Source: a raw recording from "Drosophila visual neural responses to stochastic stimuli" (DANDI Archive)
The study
The authors image neurons of the motion-detection circuit in the optic lobe of living fruit flies during visual stimulation. They change ion channel expression in single cell types to ask how the timing of excitatory and inhibitory inputs relates to the speed tuning of motion detection. Mi1 is a medulla neuron that excites T4, the direction-selective cell for moving light edges.

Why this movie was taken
It is one of many recordings of Mi1 voltage in control flies and in flies expressing the bacterial sodium channel NaChBac in Mi1; this female is a NaChBac fly. It was not chosen for what it shows and may be uneventful. The single grey panel is two-photon fluorescence (930 nm) of the voltage indicator ArcLight in Mi1, which dims slightly on depolarisation. The clip covers 0 to 59.69 s in 195 frames, each averaging 4 raw frames at a stated 13 Hz (the series header says 3 Hz, taken to be an error). Averaging and smoothing may hide fast or small signals. The stored frames appear already motion-corrected, so jumps or black margins may occur; bleaching is uncorrected. Contrast is fixed, scale and orientation are unknown, and the stimulus during the clip is not stored. Horizontal stripes or uniform flicker are probably stray stimulus light.

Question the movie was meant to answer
How does the membrane voltage of Mi1 neurons expressing NaChBac respond over time to visual stimuli, compared with controls?

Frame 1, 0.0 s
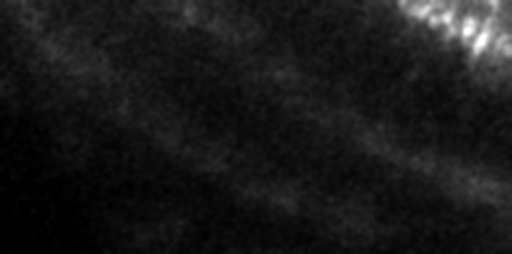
Mi1 neurons repeat once per column across the medulla, each sending a neurite through its layers with arbors mainly in M1, M5 and M9-10, as known from anatomical work. Light hyperpolarises L1, which then releases less inhibitory glutamate, so Mi1 depolarises to brightening and excites T4 dendrites in M10. Mi1 signals largely with graded voltage, so its membrane and channel properties shape the timing of T4's excitation. NaChBac, a voltage-gated sodium channel that opens on depolarisation and inactivates slowly, adds a regenerative inward current; the experiment asks how this alters the size and time course of Mi1's response.

Here ArcLight marks Mi1 membrane in one dense row of short, elongated profiles, with two much fainter bands roughly parallel to it. The spacing suggests neighbouring columns, so the row is probably one layer of Mi1 arbors and the faint bands other strata, sparsely labelled or partly out of focus; without a layer marker I can't name them, and a contribution from cell bodies isn't excluded.

The voltage state can't be read yet. Brightness differences between profiles reflect indicator amount and focus as much as voltage, and stimulus timing is unknown. Depolarisation should appear as slight dimming of the same profiles over time.

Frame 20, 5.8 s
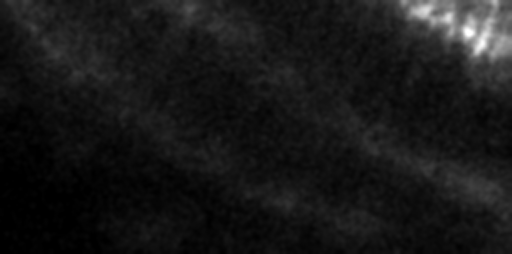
The Mi1 arbors lose about 4% of their ArcLight fluorescence across the row over these six seconds, mostly between about 4 and 5.5 s. Several neighbouring columns dim by a few percent each, and the two faint bands end about 2-3% lower. The brightest elongated profile is also less sharply bounded by 5.8 s, and its neighbour at the edge of the field loses its distinct spot and becomes a broader patch.

A depolarisation shared by these cells would dim ArcLight in this way. Under two-photon light ArcLight falls by about a third for a 100 mV step in cultured cells [PMC4242678], so 4% would mean roughly 10-15 mV. The changed outlines, however, point to at least some movement in depth, and slow bleaching would add to the loss. The movie can't separate these causes, and without stimulus timing or a control fly the dimming can't be assigned to NaChBac. Any brief, few-percent response in a single column would be hard to see beside it.

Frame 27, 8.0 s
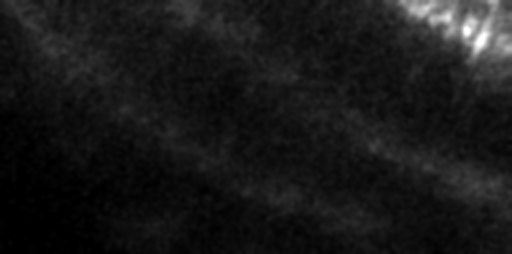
The Mi1 arbors show no further shared voltage change over these two seconds, and the row stays about 4% dimmer than in the first four seconds. What differs is mostly how sharply individual columns are resolved. The brightest elongated profile, blurred at 5.8 s, is better defined by 8.0 s, with a clearer dark gap from its rounder neighbour, but its mean fluorescence regains only a percent or two. Hyperpolarisation would brighten ArcLight, but it should not sharpen an arbor or open a gap beside it, so the brain probably moved slightly in depth.

Because the outline recovers while the brightness of the row does not, the earlier dimming may have had two parts, a passing shift in focus and a loss that lasts. A lasting loss fits a slower change in depth, bleaching or a held depolarisation, and these frames can't choose between them. The fainter bands are a few percent down until about 7.4 s and back by 8.0 s, which the row does not follow.

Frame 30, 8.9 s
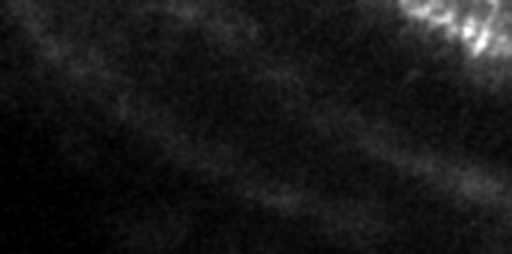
The Mi1 arbors in the bright row show no clear voltage response over this second, while the two faint bands dim together by about 4-5% between 8.0 and 8.6 s and are still low at 8.9 s. If the bands are other layers of the same Mi1 cells, a depolarisation should spread along each small neuron and dim the row as well, which it does not. A slight tilt or depth shift affecting the dimmer layers is likelier. The brightest arbor keeps its intensity but loses the thin tapering end it had at 8.0 s, which also fits a passing change in focus.

Timing also limits what can be seen. In other work, Mi1's response to a brief flash peaks within roughly a tenth of a second, whereas each frame here pools about 0.3 s, so a fast depolarisation would be diluted. A response prolonged by NaChBac might survive this averaging better, but none stands out in the row.

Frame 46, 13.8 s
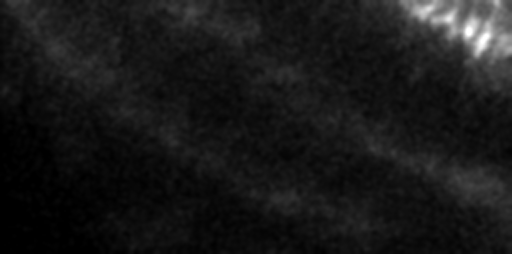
The Mi1 arbors hold a steady mean fluorescence over these five seconds, with no lasting dimming shared across the row. The brightest arbor stays bright and similar in outline. The sharpest change is one frame at 10.5 s, when the paler outer profile drops by about 12%, the diffuse glow beside it by about 9% and the rounder neighbour by about 4%, while the brightest arbor does not dim; most of this has passed within about half a second. So uneven a drop, strongest at the edge of the field, fits a small movement better than a depolarisation shared by these cells. The two faint bands, low at 8.9 s, drift back up by 13.8 s.

NaChBac in other neurons commonly produces plateau-like depolarisations longer than 100 ms [PMC12487611], so a regenerative event in Mi1 could well fill about one frame. The 10.5 s dip has that duration and can't be fully excluded as an event in one column. It is not repeated here, and its timing against the stimulus is unknown.

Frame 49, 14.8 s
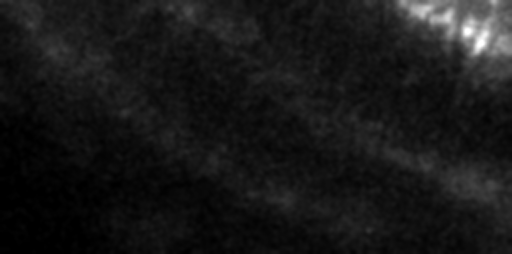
The Mi1 arbors dim together at the end of this second. The row's mean ArcLight fluorescence falls by about 5% between 14.2 and 14.8 s. The brightest arbor, its rounder neighbour, the paler outer profile and the profiles further along the row each lose a few percent, and the two faint bands are lower as well. A brief depolarisation shared by neighbouring Mi1 cells would look like this, and 5% would correspond to roughly 15 mV if ArcLight behaves as in cultured cells [PMC4242678].

Other causes remain open. The bright core of the largest arbor narrows at the same time, which voltage should not do, so movement in depth may contribute, and a small fall in excitation light would dim every layer equally. If the fly was viewing a stochastic stimulus, as the dandiset title suggests, a chance bright period over many columns could also depolarise them together. Without the stimulus record this is only a candidate response, and NaChBac's part in it can't be judged.

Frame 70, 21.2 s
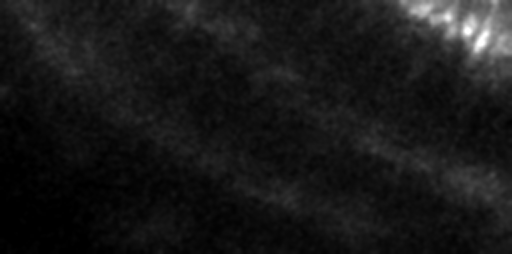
The Mi1 arbors stay dim until about 15.1 s and are back at their usual mean fluorescence by 16.0 s, so the shared dimming lasts about a second. The brightest arbor, uneven at 14.8 s, has a continuous bright core again by 16.0 s, and the two faint bands also recover. From there to 21.2 s the row varies by only a few percent, slightly brighter around 17.8-19.1 s, with no second dimming of that size.

The dip bears on one possible effect of NaChBac. In other neurons, including fly clock neurons, its expression produces long plateau-like depolarisations [PMC12487611], and a plateau shared by several Mi1 cells could dim the row for about this long. But plateaus of that kind should recur, and only one appears here. A movement in depth that settles again, or a brief change in excitation light, would look much the same. Events that are small, brief or out of step between columns could still be hidden.

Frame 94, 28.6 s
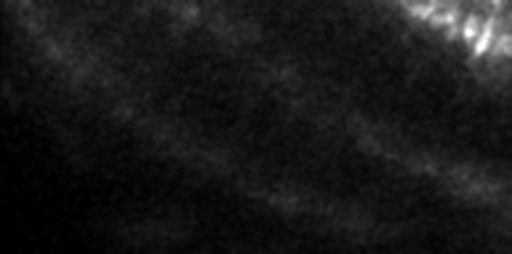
The Mi1 arbors again show no voltage change shared across columns over these seven seconds. The brightest arbor and its rounder neighbour stay bright, and the gap between them persists. The arbor looks longer at 23.7 s, shorter and less even around 26-27 s, and longer again at 28.6 s, when the profile beside it is also better defined. These reversible changes in outline, with a very slight displacement of the row, fit small tissue movement better than membrane potential. The two faint bands stay within their flicker.

A flat baseline leaves open how much NaChBac is available. In other work, this channel inactivates at steady depolarised potentials and recovers slowly, so Mi1's resting potential would set how many channels can open when light depolarises the cell. NaChBac could therefore reshape stimulus responses while leaving mean fluorescence almost unchanged, but neither its availability nor its effect can be read from these frames.

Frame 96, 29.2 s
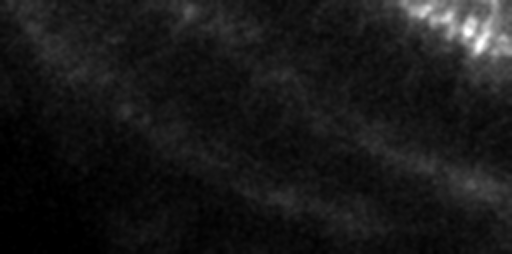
The Mi1 arbors show no lasting shared voltage change over this half second. The brightest arbor becomes broader and less sharply bounded at 28.9 s, then regains a compact, elongated core by 29.2 s, when the row sits very slightly displaced. The paler profile on its outer side breaks into a less even patch while the rounder neighbour stays bright. The two faint bands dim in the same frame, one by about 1% and the other by about 6%, and recover with the row. Blurring, recovery and displacement together favour small tissue movement over membrane potential.

Mi1's anatomy offers one further check. If the faint bands are other layers of the same Mi1 cells, a depolarisation should spread along each neurite and dim all the layers by a similar fraction, since such small neurons are probably electrically compact. Here the layers dim by unequal amounts and the row loses sharpness, so the shared timing does not point to voltage. NaChBac's effect stays unreadable.

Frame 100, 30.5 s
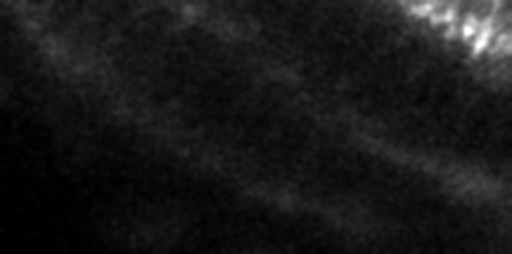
The Mi1 arbors show no voltage change shared across columns over this 1.3 s. The brightest arbor keeps its intensity throughout and looks slightly longer and narrower around 29.8 s. Its rounder neighbour looks smaller at that moment, then regains size and becomes more angular by 30.5 s, when the gap between the two is less clean. These are changes of outline no larger than earlier ones, so slight tissue movement remains the likelier cause, and the faint bands stay within their flicker.

Neighbouring columns need not agree, however. In other work, each Mi1 responds mainly to light at about one point in visual space, with an opposing surround, so a finely patterned stimulus could depolarise one column while its neighbour hyperpolarises. Lack of a shared change therefore argues only against a large depolarisation common to the row. It says little about single-column responses or how NaChBac alters them.

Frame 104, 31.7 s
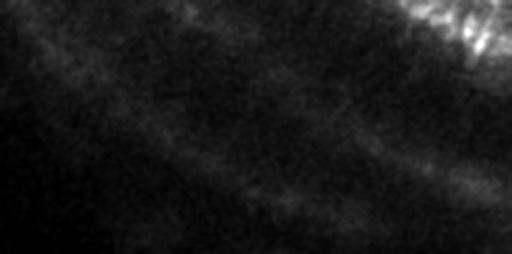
The Mi1 arbors show no shared voltage change over this 1.2 s. The brightest arbor is fullest at 30.8 s, narrower and uneven at 31.1 s, and compact again by 31.4 s, while its rounder neighbour stays bright until 31.7 s, when it looks slightly longer. A thin process continues beyond the brightest arbor's tip, toward the nearer faint band, and is clearer than average at 31.7 s, by about 15%. It is not new: it lies in the same place through the movie so far and was as clear at 1.5, 3.7 and 18.5 s. It is probably an Mi1 neurite on its way between layers, lying near the limit of what one frame can show.

The 30.8-31.1 s change is brief enough to raise the question of a single NaChBac-driven depolarisation, since ArcLight would dim and recover on that scale. But the arbor's mean fluorescence falls by only about 2% while its shape changes more, so slight movement is the better reading.

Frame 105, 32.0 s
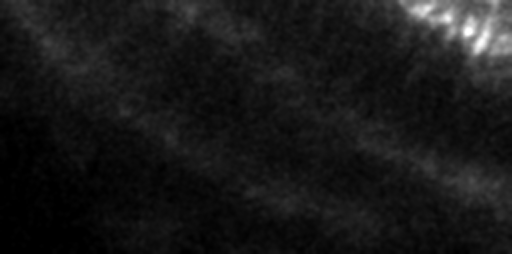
The Mi1 arbors show no shared voltage change over this single step. The thin process beyond the brightest arbor's tip returns to its usual faintness by 32.0 s, while the arbor itself stays bright and becomes longer and more continuous. The rounder neighbour, slightly long at 31.7 s, is compact and bright again.

The process loses about 14% in one step, more than the attached arbor, which changes by about 2%. In cultured cells, ArcLight changes by about a third for a 100 mV step [PMC4242678], and a neurite should share the potential of the arbor it joins, so voltage is a poor explanation. So faint a neurite varies this much from frame to frame through noise and slight changes in depth alone. Its steady place still supports reading it as part of an Mi1 cell, but no NaChBac effect can be drawn from it.

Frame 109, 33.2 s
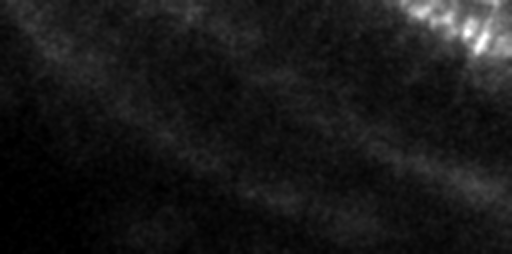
The Mi1 arbors show no shared voltage change over this 1.2 s. The brightest arbor stays bright and elongated in every frame, and its rounder neighbour remains separate, ending slightly smaller and less bright at 33.2 s. This is no larger than earlier fluctuations, so it can't be assigned to depolarisation. The thin process beyond the brightest arbor's tip stays at its usual faintness, hard to tell from the diffuse glow around it, and the nearer faint band dips briefly at 33.2 s without the row.

One limit on the readings is that the very centres of the brightest arbors reach white at this fixed contrast. Only a small part of each is affected, up to about a tenth of its area, so the mean of a whole arbor should still follow a depolarisation. The paler outer profile is not clipped, but it lies at the edge of the field and varies more with movement. Neither shows a sustained drop here, so a large NaChBac-driven depolarisation lasting several frames is unlikely in these columns, while smaller or briefer responses remain possible.

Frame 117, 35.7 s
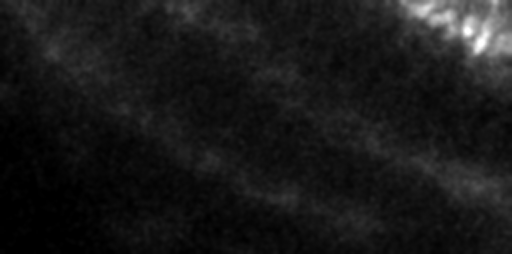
The Mi1 arbors hold their mean fluorescence over these 2.5 s, with no dimming shared across columns. The clearest change is in one profile: the paler outer one brightens by about 7-10% from 33.5 to 34.5 s and returns to its usual level by 35.1 s, while the rest of the row stays within about 3%. Hyperpolarisation of that one column would brighten ArcLight, as might happen if its point in visual space darkened, but 7-10% would need some 20-30 mV by the response in cultured cells [PMC4242678]. The profile lies at the edge of the field, where small movement brings membrane in and out, so movement is at least as likely. The brightest arbor alternates between an evenly bright core and one concentrated toward its tip, which fits slight movement too.

A steady mean elsewhere needn't mean that NaChBac left these cells unchanged. In some mammalian neurons, NaChBac expression is followed by a compensatory increase in inhibitory input, and in fly Kenyon cells it lowers excitability [PMC12487611]. Mi1 might likewise adjust its own conductances or inputs, but that is a guess, and testing it would need stimulus-locked responses compared with control flies.

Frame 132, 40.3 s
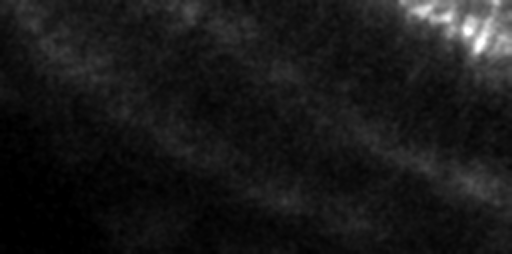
The Mi1 arbors show small shared swings over these 4.6 s but no lasting voltage change. The row dips by about 2% below its mean around 36.3-36.6 s, then rises to 2-3% above it by 39.4-40.3 s, when the faint bands are slightly bright as well. Swings of this size could be voltage, movement or excitation light, and nothing here ties them to NaChBac. The brightest arbor and its rounder neighbour stay bright and separate throughout.

A faint, thin streak lies in the dark zone between the row and the nearer band, within about 15 degrees of the brightest arbor's long axis. One frame barely shows it, as at 40.3 s, but it has been in the same place since the start, along with several others that cross the same zone. They are almost certainly thin neurites running along the columns. Mi1 neurites cross the medulla layers in this direction, so these neurites support reading the row and the nearer band as layers of the same cells. Graded voltage would pass along them between Mi1's outer arbors and its output onto T4.

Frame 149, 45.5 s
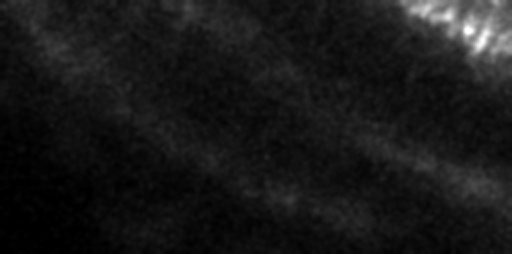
The Mi1 arbors become slightly dimmer over these five seconds. The row is 2-3% above its long-run mean at 40.3-40.6 s, about 2% below it at 43.4-44.0 s, and 3.5% below it at 45.5 s. The brightest arbor loses the most in that last frame, about 7%, with a less even core, and profiles further along the row are also down, while its rounder neighbour falls by only about 2%. The faint bands do not dim.

If the bands are layers of the same Mi1 cells, a depolarisation should dim them by a similar fraction, so a change in depth that favours the bands over the row is likelier, perhaps with some bleaching of the brighter layer. The bands sit on more background, which would dilute a real signal, so a small depolarisation isn't excluded. The thin neurite between row and band holds its place and its average contrast; its comings and goings by eye are noise, not changes in the cell.

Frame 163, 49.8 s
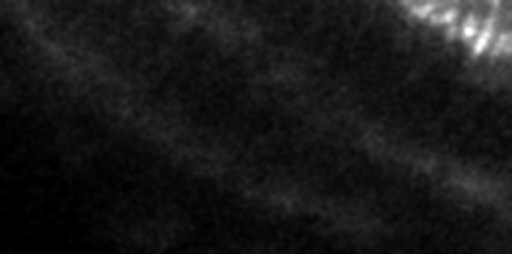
The Mi1 arbors regain most of the fluorescence lost at 45.5 s. The row recovers from 3.5% below its mean to about 1% below by 46.2-46.8 s, stays slightly low until about 49.2 s, and reaches its mean again at 49.8 s. The brightest arbor, dimmer and uneven at 45.5 s, has a bright core again by 46.2 s and looks longer and more continuous at 49.8 s. Its rounder neighbour is about 5% weaker around 47.7-48.3 s and recovers. The reversal rules out bleaching as the cause of that dip, and the mismatch between neighbours and the changed outlines fit slight focus shifts better than voltage.

Bleaching and depolarisation both dim ArcLight, so together they would add. The row ends these four seconds about 4% below its first few seconds, but most of that was lost by 6 s and the level since has been nearly flat. A gradual NaChBac-driven depolarisation building over the recording is therefore unlikely, unless movement in depth offset it. Brief, stimulus-locked responses remain untested.

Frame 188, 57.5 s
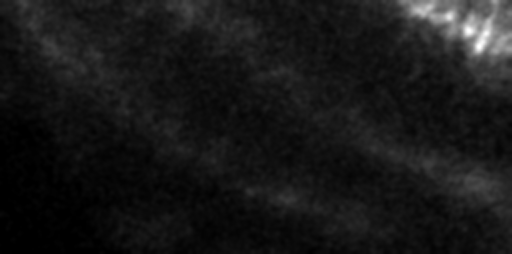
The Mi1 arbors dim together at 52.0 s and stay dimmer. The row's ArcLight fluorescence steps down by about 3-4% within one frame and remains low to 57.5 s, with every profile measured along it down by about 2-4% on average. The row blurs from 52.0 to 52.6 s and sits very slightly displaced. The rounder neighbour fades and lengthens around 52-53 s, and the brightest arbor is uneven at 52.3 s but has a solid core again from 53.5 s.

A sustained depolarisation of roughly 10 mV would dim the row by this much, and a channel that holds Mi1 depolarised could do it. The evidence leans the other way. The step starts with a loss of sharpness and a shift of the tissue, and the two faint bands, probably other layers of the same cells, fall by at most about 1.5%. A small movement in depth that leaves the row less well focused explains this better.

Mi1 excites T4 by releasing acetylcholine [PMC6338461], so a true lasting depolarisation would raise the background drive to T4. These frames can't show that it did.

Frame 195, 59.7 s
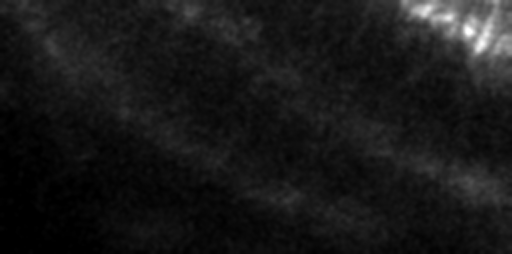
The Mi1 arbors end the minute dimmer than they began. The row stays about 3% below its long-run mean through these two seconds and about 7% below its first few seconds. The brightest arbor has an uneven core at 59.4 s and is longer and more continuous at 59.7 s, while its rounder neighbour remains distinct. The two faint bands are as bright as before, or slightly brighter.

The row lost this brightness mainly in two falls, around 4-6 s and at 52 s. The second came with blurring and without a matching loss in the bands, so a change in depth is the likelier cause, and bleaching of the brighter layer may add. A depolarisation of roughly 10-20 mV shared by the row is not excluded by the brightness alone, but nothing here requires it.

Any NaChBac effect is probably in brief, graded responses that set when T4 receives its excitation. Testing that needs each column's fluorescence aligned to the stimulus, compared with control flies, and corrected with a voltage-insensitive label for movement.

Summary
Mi1 neurons repeat once per column of the medulla and excite T4 dendrites when light brightens, mainly through graded depolarisation, as known from other work. NaChBac should add a slow regenerative sodium current that could reshape that response.

ArcLight shows one bright row of closely spaced Mi1 profiles, probably arbors of neighbouring columns, and two much fainter bands, probably other layers. Thin neurites cross between the row and the nearer band throughout the movie. The row's fluorescence is not quite steady. It falls about 4% by 5.5-6 s, stays nearly level until about 43 s, then sags slightly and steps down another 3-4% at 52.0 s, ending about 7% below its start. It also dims as a whole by about 5% between 14.2 and 14.8 s and recovers by 16.0 s. Single profiles change too: the paler outer one drops about 12% at 10.5 s and brightens 7-10% at 33.5-34.5 s. The 52 s step comes with blurring, and the faint bands hardly follow it, so movement in depth is its likelier cause. The dip at 14.8 s also appears in the bands and is the best candidate for a shared voltage change, but it could equally be movement or excitation light.

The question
This movie does not answer how NaChBac changes Mi1's voltage response. Stimulus timing is missing, and each frame pools about 0.3 s, so brief responses of a few percent would be diluted. In this recording a dimming of 5% shared by the row for about a second would stand out, while one of 3% would be missed nearly half the time. Five percent is roughly 15 mV if ArcLight responds as in cultured cells [PMC4242678]. Mi1 therefore shows no repeated large depolarisation common to these columns, only the single dip at 14.8 s. The lasting losses at 4-6 s and 52 s are small enough to be depth change or bleaching, and a depolarisation of 10-20 mV can't be excluded from them. Control flies in the same dataset show drops at least as large over one or two frames and slow swings of similar or larger size, so none of these changes marks NaChBac. Depolarisation already present at 0 s, or columns responding out of step, would not be detected.

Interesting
1. The row and both faint bands dim together at 14.8 s and recover within about a second. A shared depolarisation would do this, and in other neurons NaChBac commonly gives plateaus longer than 100 ms [PMC12487611]. I am unsure, because it happens once and controls show similar drops. Aligning the dip with the stimulus record, and imaging a voltage-insensitive label alongside ArcLight, would test it.

2. Several thin neurites cross the dark zone between the row and the nearer band, fixed in place from start to end although single frames barely show them. I am fairly confident that they are Mi1 neurites linking two layers, since a control fly shows the same arrangement more clearly. A depth stack with a layer marker would name the layers and show which arbors contact T4.

3. The row steps down at 52.0 s while the faint bands barely change. I think a depth shift is likely, since small Mi1 cells should be nearly equal in potential along their length, but background in the bands could hide a few percent. Recording several depths at once would separate focus from a voltage change confined to one layer.

